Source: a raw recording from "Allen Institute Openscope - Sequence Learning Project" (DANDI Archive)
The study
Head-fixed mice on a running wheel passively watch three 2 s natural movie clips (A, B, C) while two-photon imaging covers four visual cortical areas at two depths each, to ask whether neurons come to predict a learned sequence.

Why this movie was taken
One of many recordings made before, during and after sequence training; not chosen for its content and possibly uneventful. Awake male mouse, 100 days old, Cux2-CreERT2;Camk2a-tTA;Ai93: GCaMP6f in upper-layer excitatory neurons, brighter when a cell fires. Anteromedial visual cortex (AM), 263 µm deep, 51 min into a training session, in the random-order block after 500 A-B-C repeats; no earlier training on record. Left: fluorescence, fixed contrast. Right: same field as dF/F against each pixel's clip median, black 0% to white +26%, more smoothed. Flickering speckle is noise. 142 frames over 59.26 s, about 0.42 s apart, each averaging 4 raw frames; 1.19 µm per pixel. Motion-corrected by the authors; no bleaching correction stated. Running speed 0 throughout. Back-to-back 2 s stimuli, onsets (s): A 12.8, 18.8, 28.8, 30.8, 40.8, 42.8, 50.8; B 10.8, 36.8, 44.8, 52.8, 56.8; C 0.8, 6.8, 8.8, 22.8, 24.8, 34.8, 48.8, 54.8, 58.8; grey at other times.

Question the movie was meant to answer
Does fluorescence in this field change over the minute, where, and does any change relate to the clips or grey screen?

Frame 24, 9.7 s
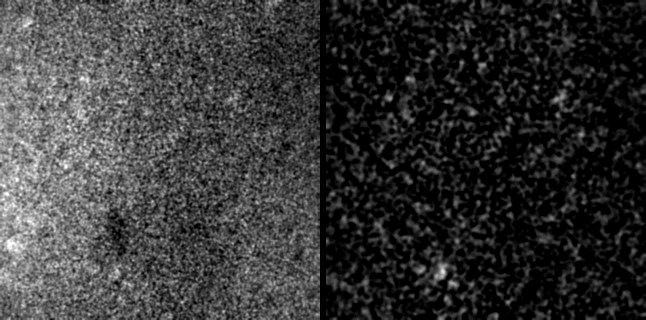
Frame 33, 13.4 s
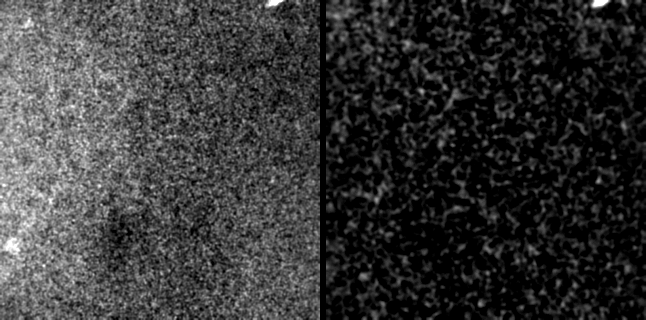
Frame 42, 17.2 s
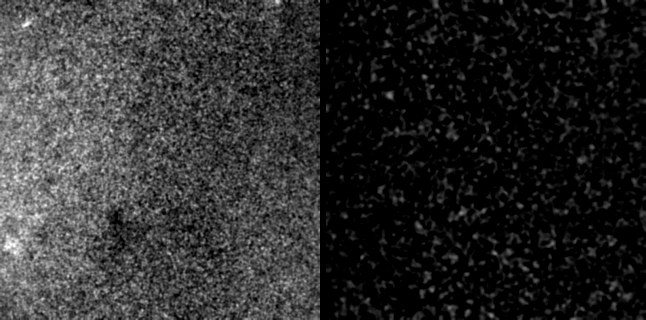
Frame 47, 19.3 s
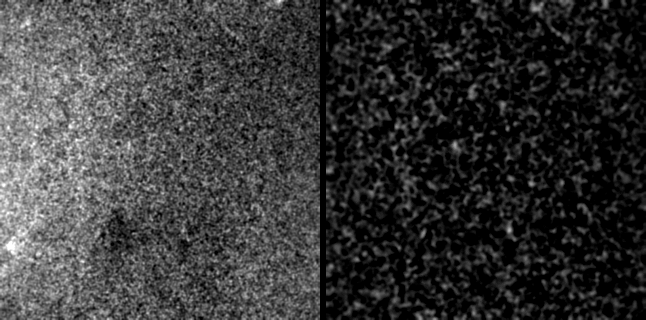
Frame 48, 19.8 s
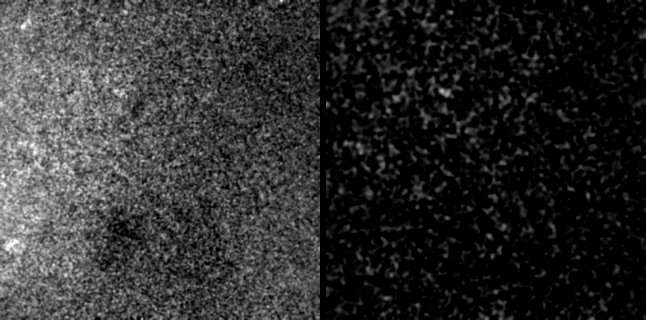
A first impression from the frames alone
Several cells are active in the second C of both C-C repeats, where training predicted A. The movie has two complete back-to-back C pairs (6.8/8.8 s and 22.8/24.8 s). In the second C of each, several patches stand out at about the same time: a bright one beside the vessel with a fainter one at 9.7 s, then two sustained cells with other patches from 25.6 to 26.9 s. C clips following grey or B (0.8, 34.8, 48.8, 54.8 s) show no comparable group. After 500 A-B-C repeats, A is expected after C, so a repeated C breaks the trained transition. Simple adaptation would instead predict weaker activity on repetition. The notes tested these cells against clip identity, not against the preceding clip. A violation response is only inference: there are two pairs, the active cells differ between them, the 9.7 s patches are brief, and the first C at 6.8 s also had an active mid-field cell.

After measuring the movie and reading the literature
One burst of cells, no repeat effect shown
A few brain cells lit up together near the end of one repeated film clip, but only one of the two repeats was busier than the clip before it, and five other recordings showed no reliable rise on repeats, so a reaction to a broken expectation is not shown.

First, the test that decides the claim cannot be run: C sorted by its preceding clip over the whole random-order block. What can be run here does not favour it. The second C was busier in 1 of 2 C-C pairs of this movie, and in 2 of 4 C-C pairs in two other movies.

The patches themselves are seen. In the C at 24.8 s two soma-sized spots rise by about 10-13% for three to four frames and two more peak at 26.9 s, as the clip ends. In the C at 8.8 s a patch beside the vessel and a fainter one on the right appear at 9.7 s, for one or two frames; the right one returns during the next B. Motion, focus and repeated frames do not explain them.

Calling both events a second-C response does not hold. In pair 1 the first C had 7 peaks and the second 2; in pair 2 it was 1 and 5, and one of those five was already active in the first C. The two second Cs share no peak location, and none of the four burst cells crosses threshold in any other complete C. Measurements on the other side: both second Cs together give p=0.014 by circular shift, and the burst is the largest, relative to its movie, of six movies. But pair 1 alone gives p=0.21, and without frames 62-65 the result is p=0.15. Repeats fill 14% of the movie, so one burst in them is unremarkable. Field activity was also lower when the comparison Cs were shown.

Across four post-training movies, 14 immediate repeats had more peaks in 6 and fewer in 8. Untrained non-repeat transitions were slightly more active than trained ones, within error. Three of five other movies lean towards repeats, none significantly. They differ in area, depth or mouse, so this is a weak test. The same mouse and area already showed one C-C rise before training, while running.

My reading is sparse, variable activity with one co-active burst whose cause is untested. A 1-2% rise of the whole field at that time would fit a state change. Averaging four raw frames and dividing by the clip median cannot create localised patches (inference), but a one-minute excerpt with two pairs can easily create the apparent pattern, and cross-talk from a paired plane is unchecked.

The nearest paper opened, PMC10849505, found raised V1 activity when an image was held and no response to substitution; PMC12803279 found suppression to an unexpected repeat. Brief episodic movie responses are known (PMC8397750). Nothing new is established.

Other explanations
1. Violation response to C where A was trained: about 5%. For: pair 2, p values listed above. Against: pair 1. Pooled over four post-training movies, 14 immediate repeats: 6 up, 8 down in count; 6 of 14 up in area. Relative area: violating non-repeats 1.10 +/- 0.12 (n=18), trained transitions 0.93 +/- 0.15 (n=22), repeats 1.05 +/- 0.30 (n=14). The small excess of violating over trained transitions goes in the claim's direction but is within error; in the two random-only movies it reverses (0.86 against 1.18), which also goes in the claim's direction, though one of those mice had three earlier training sessions.
2. Late-clip responses of unreliable C-driven cells: about 10%. Against: 0 of 4 burst cells recur in seven other Cs.
3. A state or arousal fluctuation as the cause of the burst: a possible mechanism within the best explanation, not an alternative to it. For: whole-field brightness up 1-2% in frames 62-65, r=0.42 with active area. Running 0; pupil not available, so untested.
4. Axial motion, neuropil or cross-talk from the paired imaging plane: about 5%. Motion checks are negative; cross-talk cannot be tested, as the other planes are not supplied.
5. Slow decline in activity (area per 10 s 3.7, 3.3, 5.3, 2.6, 2.7, 1.2) confounds the contrast with the Cs at 34.8, 48.8 and 54.8 s.

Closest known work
Nearest: PMC10849505 (opened, passages), two-photon L2/3 V1 after multi-day ABCD training: no prediction-error response to ordinal substitution, but elevated activity when a transition was omitted by holding the previous image (ABBD), the closest analogue of C-C. Differs: V1, still sequence elements, many trials, B-selective cells.
PMC12803279 (opened, passages): L2/3 V1 global/local oddball; an extra A in place of B was suppressed despite global deviance, opposite to the claimed boost. Gratings, V1.
PMC9981605 (opened, passages): GCaMP6f V1, larger gain to unexpected gratings. Same general idea; no clip repetition.
PMC8397750 (opened, passages): V1 L2/3 cells respond to natural movies in sparse, stochastic, brief episodes; matches the activity here. Different area, no sequence training.
PMC8376248 (abstract only): co-active L2/3 ensembles, some transient.
Left as new: nothing established; only the untested case of C-C after A-B-C training in AM.

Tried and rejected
Response lags of 0, 0.4, 0.8 s and thresholds of 4.5-6 z, and a threshold-area measure, never put pair 1's second C above its first; the nearest are ties (11 peaks each at z 4.5, lag 0; 2 each at z 5.5). At z 6 and lag 0.8 s the second C has 2 peaks and the first 1, the only setting that favours the claim. Adding A-A to C-C raised the mean, carried by the one burst. Negative patches and template correlation gave no sign of axial motion. Burst cells in other Cs: none above threshold. The detector leaves out a narrow edge margin; the bright soma near (10,244) brightens at 25.2-25.6 s but reaches only 2.4 SD, so it may add a cell to pair 2.
Not runnable here: the full random-order block sorted by preceding clip, pupil data, the paired imaging plane, and C-C pairs in this field after training in another session.

